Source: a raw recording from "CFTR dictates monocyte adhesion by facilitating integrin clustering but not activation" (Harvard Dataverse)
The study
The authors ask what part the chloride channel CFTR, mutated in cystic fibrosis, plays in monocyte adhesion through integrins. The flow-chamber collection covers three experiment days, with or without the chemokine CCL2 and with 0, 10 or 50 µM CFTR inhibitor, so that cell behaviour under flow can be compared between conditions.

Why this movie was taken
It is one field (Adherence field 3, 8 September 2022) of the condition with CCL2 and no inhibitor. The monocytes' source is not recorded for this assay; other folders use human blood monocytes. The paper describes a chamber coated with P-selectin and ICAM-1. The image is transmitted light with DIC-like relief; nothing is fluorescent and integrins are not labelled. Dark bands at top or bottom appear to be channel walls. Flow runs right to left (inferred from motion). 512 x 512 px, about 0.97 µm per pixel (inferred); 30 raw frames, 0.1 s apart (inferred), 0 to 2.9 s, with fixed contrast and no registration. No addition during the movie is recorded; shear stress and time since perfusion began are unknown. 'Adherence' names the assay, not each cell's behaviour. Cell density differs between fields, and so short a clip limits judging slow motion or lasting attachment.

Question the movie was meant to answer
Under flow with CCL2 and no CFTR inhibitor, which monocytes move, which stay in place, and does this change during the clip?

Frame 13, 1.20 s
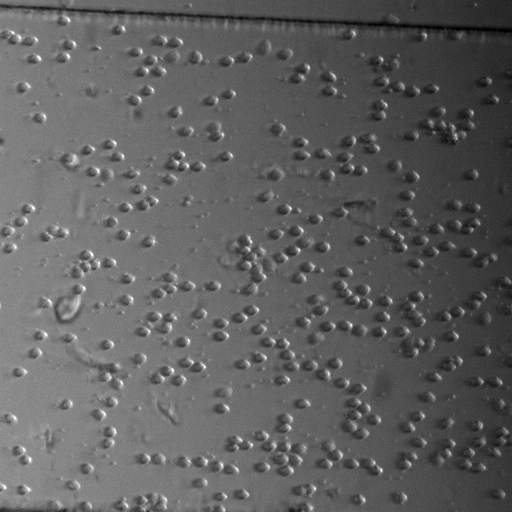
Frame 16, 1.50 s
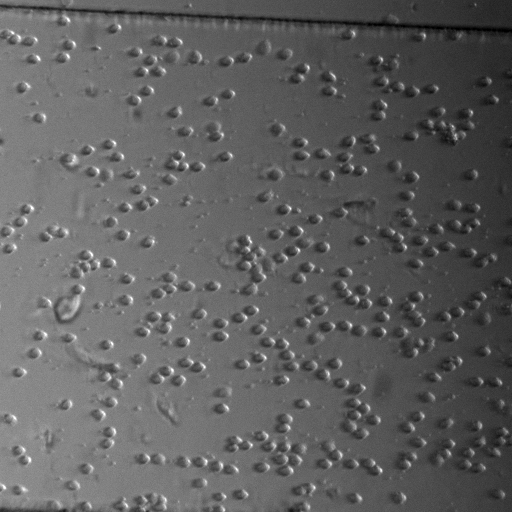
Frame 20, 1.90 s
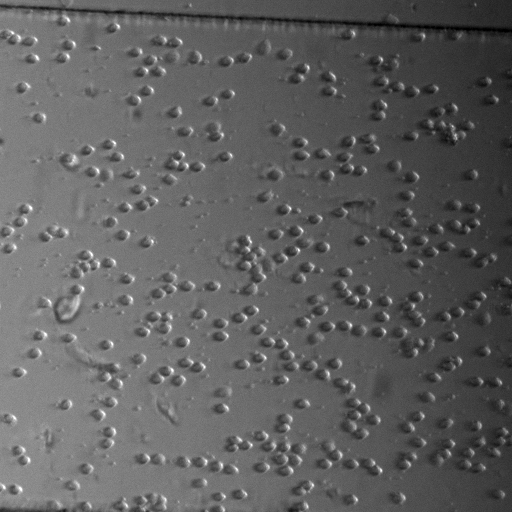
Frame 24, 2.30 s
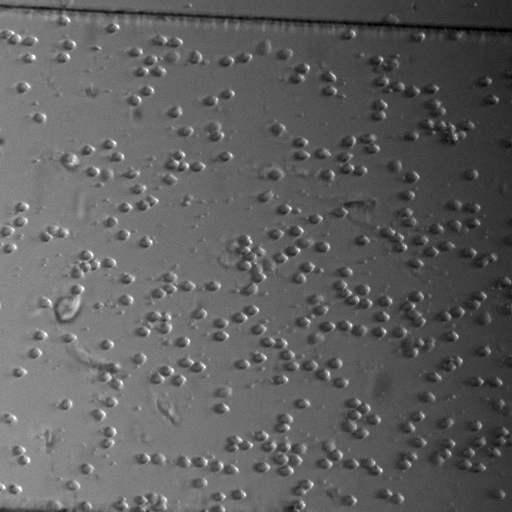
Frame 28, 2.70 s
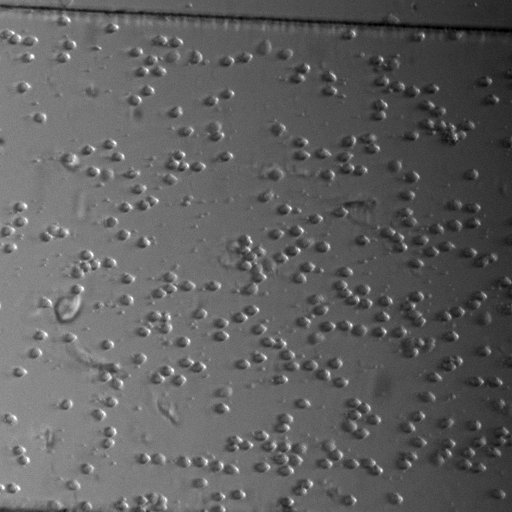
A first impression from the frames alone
Slips may be of two kinds: brief free flight, or braked sliding over several frames. At stream speeds of millimetres per second, a 6-10 µm hop needs only a few milliseconds, so the 60-100 µm/s averages may hide free flight with almost immediate recapture. The cluster cell differs: by the notes it moves about 3 µm, then 10 µm, then a little more before it is sharp again, which looks like motion slowed across several frames. In neutrophils on P-selectin, membrane tethers can extend and brake a cell in this way. Which kind occurs would separate rapid bond re-formation from tether-limited motion, and one average speed cannot. Contact with a neighbour could also brake the cell.

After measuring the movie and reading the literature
Slipping monocytes show no clear two kinds
A monocyte thought to brake during its slip mixed a possible short slide, a quick hop and a stop against a neighbour, and 25 of 26 other slips also spread over two or more frame steps, so two separate kinds of slip are not shown.

The tests that would settle this, high-speed recording and a membrane dye, cannot be run on these movies. Of those that could be run, one went against my first reading: frame 18 of the cluster cell matches a glide, not a hop. The test for two groups is too weak to exclude them.

A monocyte held in flow slips when attachments let go. The first reader proposed two kinds of slip, brief free flight and braked sliding, with one cell in a cluster as the braked example.

That cell's steps are real: 3.9, 8.8, 2.0 and 1.4 px, far above drift. The sequence is more complex than one slowed slide. Frame 18 fits a slide of a few pixels. Frame 19 holds two images of the cell, as when it rests, jumps and rests within one exposure, and lies inside the simulated hop range and outside the glide range. In frames 20-22 the cell rests against a neighbour that hardly moves. In frame 23 it is an arc over that neighbour, and by frame 24 it is beyond it. The arc fits neither simple model.

The contrast with one-step singles fails. Of 26 other slips in five movies, 25 spread over two steps or more and 20 over three or more. Exposure explains a split into two, not the longer ones. The spread is as wide with no cell within 15 px as with one. Of 18 transition frames, 7 match a hop and not a glide, 1 matches a glide, 6 are undecided and 4 fit neither. Hops shorter than a frame are thus supported in a minority of tested frames, and averages over a frame hide them.

Whether slips fall into two groups is open. Unimodality is not rejected, but the test found planted groups in only 40% of trials, and a two-component fit is preferred for late motion and peak step though not for total distance. I favour one mixed range, at about 60%.

What is seen is cell position and blur. Bond breakage, recapture and tethers are untested. Tethers could slow the cluster cell in frame 18 or isolated cells after a hop; several tiny hops, rolling, or rotation of the DIC highlight would look alike. The claims cover 26 slips and one cluster cell, with and without CCL2; inhibitor movies were not opened.

The raw movie is a single image plane without averaging. Its 0.1 s sampling and long exposure do shape the apparent step counts. The source paper could not be read. Neutrophils on P-selectin are known to jump when a tether breaks and slow in the next frame (PMC4928115). What remains is an unlabelled monocyte example of known behaviour.

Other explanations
1) Tether-limited braking of the cluster cell. FOR: f18 matches a glide and not a hop, before contact; tether force rises with extension rate. AGAINST: f19 matches a hop; the stop coincides with contact; no tether resolvable. Several tiny hops in f18 would also look like a glide. About 25%.
2) Two true classes of slip. FOR: two-component mixture preferred for late motion (BIC gain 7.7) and peak step (3.4). AGAINST: unimodality not rejected for late motion (p=0.16), total (0.87) or peak step (0.72); one component preferred for total (BIC -6.3); but the test found planted 20/6 groups in only 40% of trials (all). A skewed single range also gives a BIC gain. About 25%.
3) Tether-limited creep after the hop in isolated cells. FOR: main y211 (-9.6, -0.9, -1.9, -2.25, -1.0 px) and other2 y481 (-7.6, -3.0, -1.4, -1.25 px) slow with no cell within 18 px. AGAINST: excess at +2 frames is -0.13 px (p=0.008), mirrored by -0.17 px (p=0.012) before the hop; rolling or rotation of the DIC highlight fits as well. About 35% for the creep.
4) Sampling: one hop inside an exposure is split over two steps. Real, but cannot explain the 20 of 26 slips over three steps or more.
5) Drift or frame blending: drift at most 0.26 px, frame difference steady at 3.14-3.29. The separate per-frame noise measure is quantised at 2.97 and uninformative. Under 5%.

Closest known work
Nearest: PMC4928115 (opened in passages). Dyed mouse neutrophils on P-selectin make a forward microjump when a tether breaks; first-frame displacement is 1.7 times the next (n=22). Same: a jump then slower motion on P-selectin. Differs: neutrophils, tethers seen, 10 dyn/cm2. Left as new: only an unlabelled monocyte example, including one pass over a neighbour. PMC8230032 (review, passages): tether force rises with elongation rate, rolling speeds up on breakage; neutrophils. PMC3656870 (passages): CCL2-stimulated THP-1 cells form viscous tethers on VCAM-1, described as braking; AFM, no flow slips. PMC8280113 (passages): tethers and slings in leukemic cells on E-selectin. PMC4474963: abstract only. Searches 8, 21, 22, 31, 32, 33 returned no title or abstract on two slip kinds in monocytes.

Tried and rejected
First crop missed the cell (corrected). A first blur fit with fixed smear left large residuals and was replaced. A check had controls for only 4 frames; a check gave all 18 their own, and turned cluster f18 from undecided to glide. Post-hop tail as general evidence of braking was rejected: steps at +2/+3 do not differ from -3/-2 (p=0.30). The fraction of late motion was dropped because small denominators gave values down to -1.31; pixels are used instead. The flight streak of the cell leaving in f24 gave nothing usable. Not runnable: recording at 500-1000 frames/s, membrane dye, membrane-cortex agents.

